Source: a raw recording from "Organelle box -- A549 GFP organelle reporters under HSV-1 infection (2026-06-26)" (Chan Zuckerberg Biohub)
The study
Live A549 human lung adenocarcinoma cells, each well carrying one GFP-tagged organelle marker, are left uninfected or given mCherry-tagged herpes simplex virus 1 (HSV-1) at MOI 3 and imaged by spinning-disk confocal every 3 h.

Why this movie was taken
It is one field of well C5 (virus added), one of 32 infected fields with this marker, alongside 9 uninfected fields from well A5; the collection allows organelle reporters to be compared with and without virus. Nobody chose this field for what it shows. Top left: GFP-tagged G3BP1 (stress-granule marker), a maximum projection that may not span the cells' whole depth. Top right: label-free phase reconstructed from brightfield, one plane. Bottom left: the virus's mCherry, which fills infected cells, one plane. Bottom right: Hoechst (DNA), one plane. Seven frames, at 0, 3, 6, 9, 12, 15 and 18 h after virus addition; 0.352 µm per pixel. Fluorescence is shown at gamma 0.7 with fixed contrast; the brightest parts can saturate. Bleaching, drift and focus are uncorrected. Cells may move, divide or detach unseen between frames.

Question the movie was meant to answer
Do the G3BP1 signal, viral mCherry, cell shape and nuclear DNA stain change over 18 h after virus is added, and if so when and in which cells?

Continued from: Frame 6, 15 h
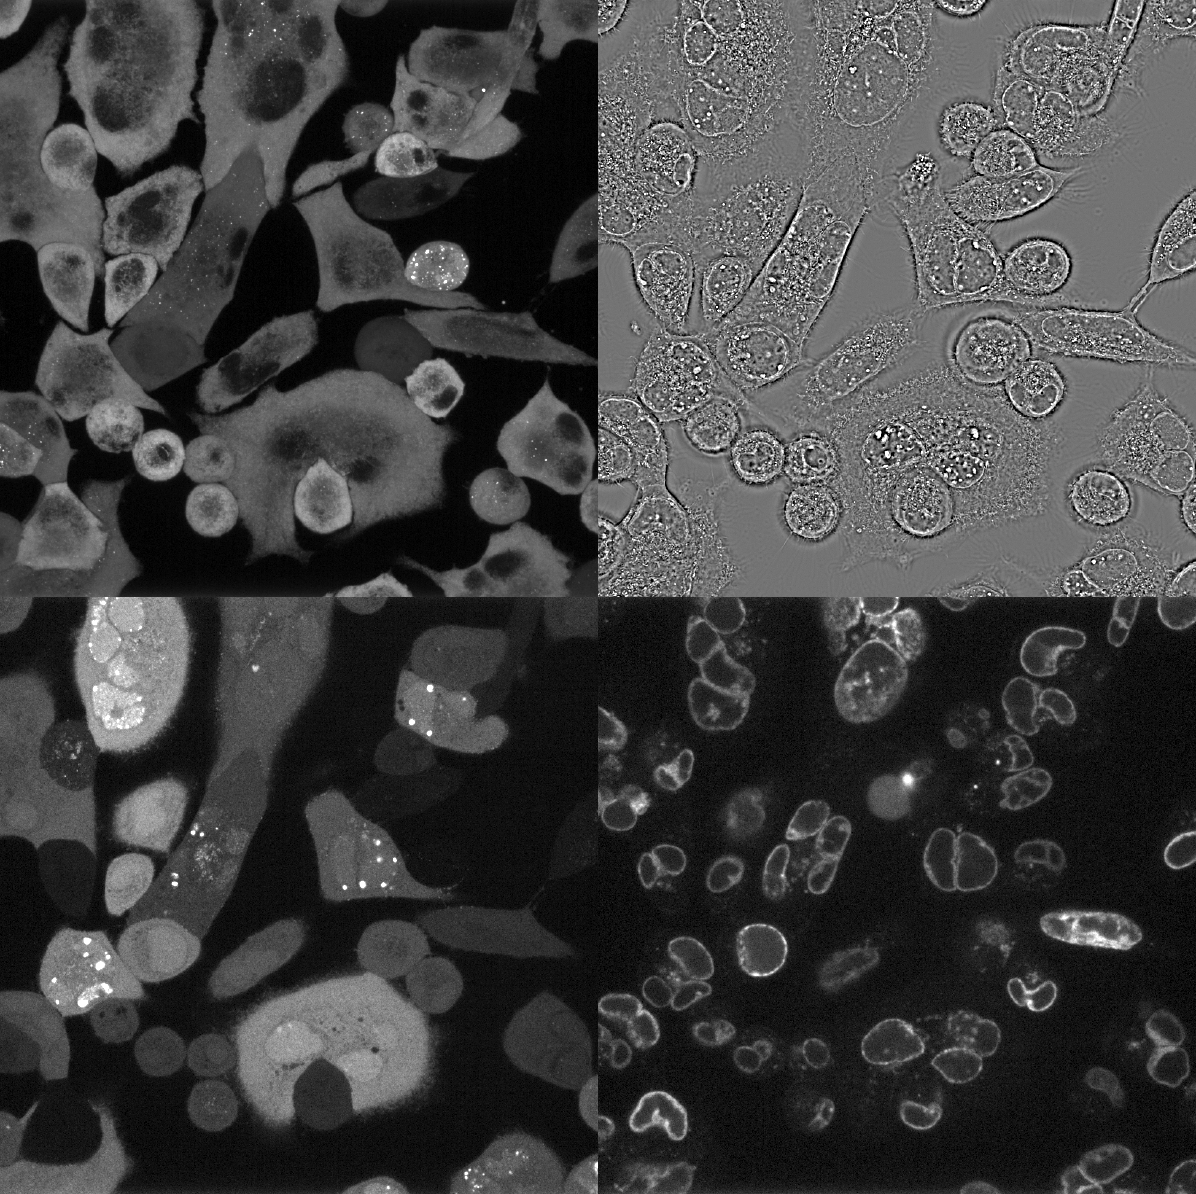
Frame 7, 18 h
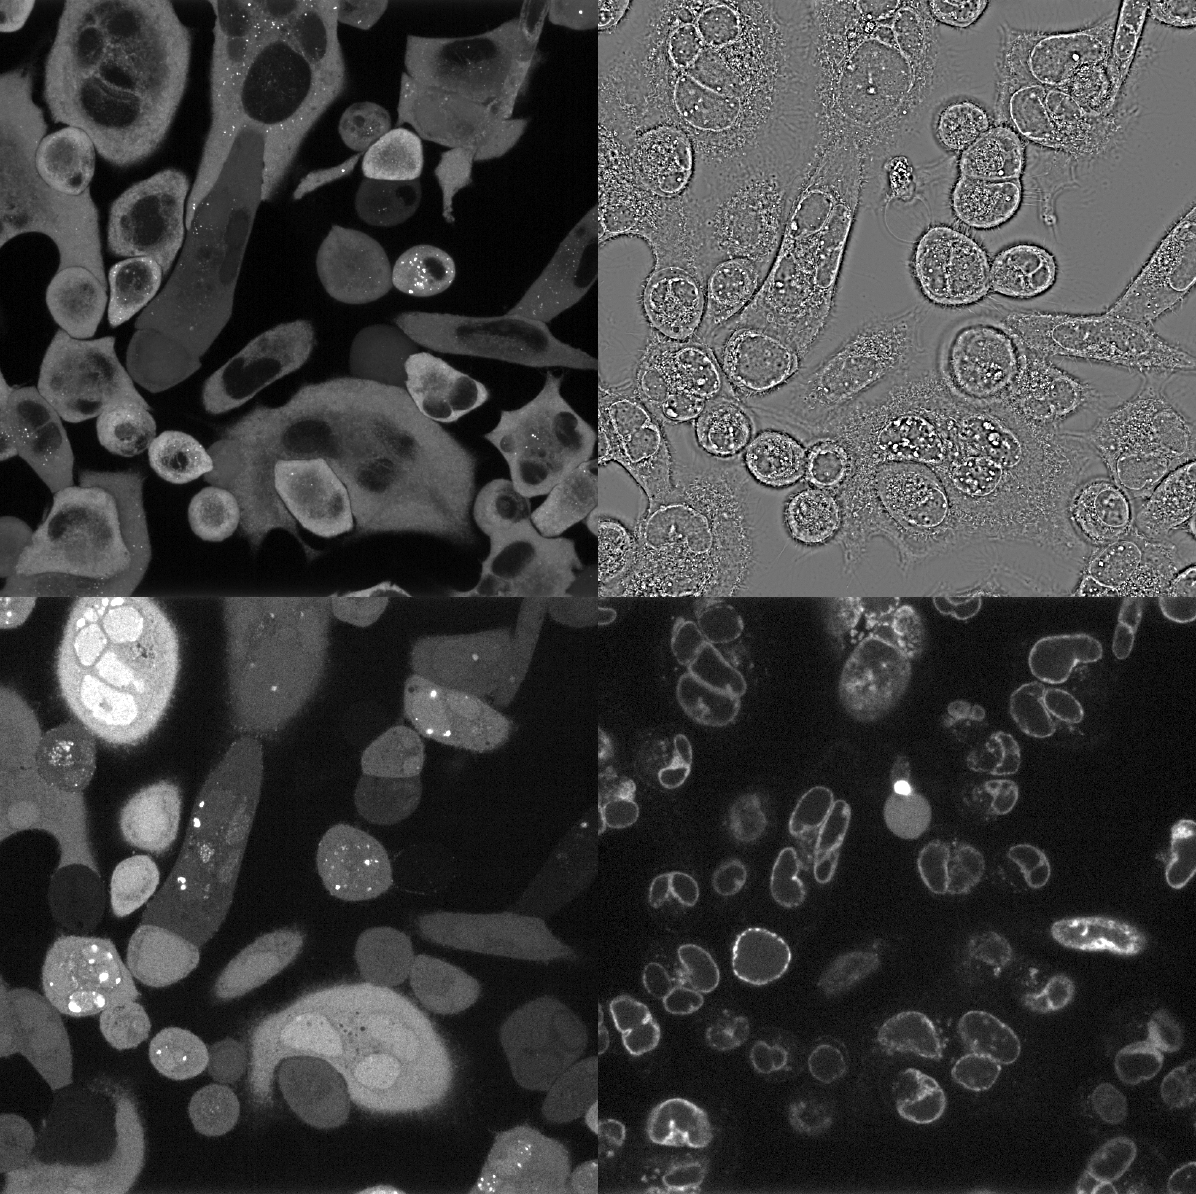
HSV-1 expression has reached its highest level yet, and nearly every cell now carries reporter. In the upper-left multinucleate cell, mCherry fills shapes that match the Hoechst rims. This makes vesicles a poor explanation for most of its earlier clusters, though not for the specks in other cells. In this cell and the giant one, G3BP1 voids over the nuclei have sharpened, so nuclear breakdown is unlikely; the weak exclusion I noted earlier was probably overlying cytoplasm.

The small cell on the giant spread further while gaining mCherry, whereas the central mCherry-positive binucleate cell rounded up with almost wholly diffuse G3BP1. Shape therefore still does not follow reporter level.

The strongest stress granules remain in the nearly mCherry-negative rounded cell, now beside a clear nuclear void. Fine puncta also persist in the mCherry-positive long multinucleate cell and top cell, so suppression is incomplete, while the strongly positive left oval cell stays diffuse. A small round cell beside the giant lost more of its G3BP1, perhaps through shutoff or leakage. Over 18 h, viral expression and chromatin margination progressed widely, and mean G3BP1 fell by about 40% where uninfected cells lost 3–7%. Granules stayed sporadic, consistent with, but not proving, viral restraint.

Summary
HSV-1 replicates in the nucleus while the host cell can answer stalled translation by condensing G3BP1 with mRNA into stress granules. At 0 h the A549 sheet was spread and G3BP1 mostly diffuse, although some cells already had abnormal nuclei. By 3 h some cells had rounded before detectable mCherry, and by 6 h the sheet had opened widely. Viral mCherry first appeared in a few cells at 6 h, marked more than half of the cell area by 9 h and nearly all by 15–18 h. Chromatin moved to nuclear rims from 6 h, most plainly from 9 h, probably displaced by viral replication compartments. From 12 h, reporter concentrated over nuclei in the giant and upper-left cells. Neighbouring infected cells probably fused by 9 and 12 h. G3BP1 never condensed broadly: puncta came and went in a minority, while diffuse signal fell, strongly in both oval cells. Shape was reversible, as some cells re-spread while expressing virus. Sporadic granules fit known viral restraint of PKR–eIF2α signalling, but the movie does not show that mechanism.

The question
Largely answered. mCherry rose from background (0–3 h) to about 17% of cell area (6 h), 59% (9 h) and 98% (18 h). Cells rounded and separated from 3 h, often before clear mCherry and sometimes reversibly. Hoechst changed from filled nuclei to hollow rims: none met a strict hollow criterion at 0 h, about 40% at 9 h and 60% at 15–18 h. Mean G3BP1 fell about 40%. Three uninfected fields showed no mCherry, almost no hollow nuclei, only 3–7% G3BP1 loss, and increasing rather than shrinking cell coverage; two more infected fields, one from a second well, repeated the infected pattern. These changes therefore accompany virus addition and are not bleaching. The uninfected fields come from one well that began sparser, so density could contribute to shape. G3BP1 puncta were widespread in a few cells at 6 h and strongest in one rounded, nearly mCherry-negative cell at 15–18 h; bright puncta did not increase steadily across the field, and uninfected cells have some too. The 9, 15 and 18 h frames show this best. The 3 h gaps limit tracking.

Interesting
1. The strongest stress granules (15–18 h) are in a cell with mCherry barely above background but hollow, marginated chromatin. It may be infected but failing to express enough viral antagonists. Granules: confident; stalled infection: tentative. Test: stain ICP4, ICP8 and phospho-eIF2α, and compare PKR-knockout cells.

2. In the upper-left cell, mCherry fills the hollow nuclei while G3BP1 remains excluded. Reporter may enter or be retained selectively, perhaps with replication compartments or through a fusion protein; general nuclear breakdown seems unlikely. Localisation: fairly confident; cause: unknown. Test: confirm the reporter construct, then take z-stacks with ICP8 and lamin staining, plus FRAP.

3. Infected neighbours probably fuse. Left of centre, a binucleate cell and its neighbour at 6 h are one cell with about four nuclear profiles at 9 h; two others at 9 h appear as one binucleate cell by 12 h, which later rounds. Fusion could spread virus directly. Moderately confident, since overlap or an unseen bridge remains possible. Test: image every 10 min with a membrane dye and mix differently labelled cells.

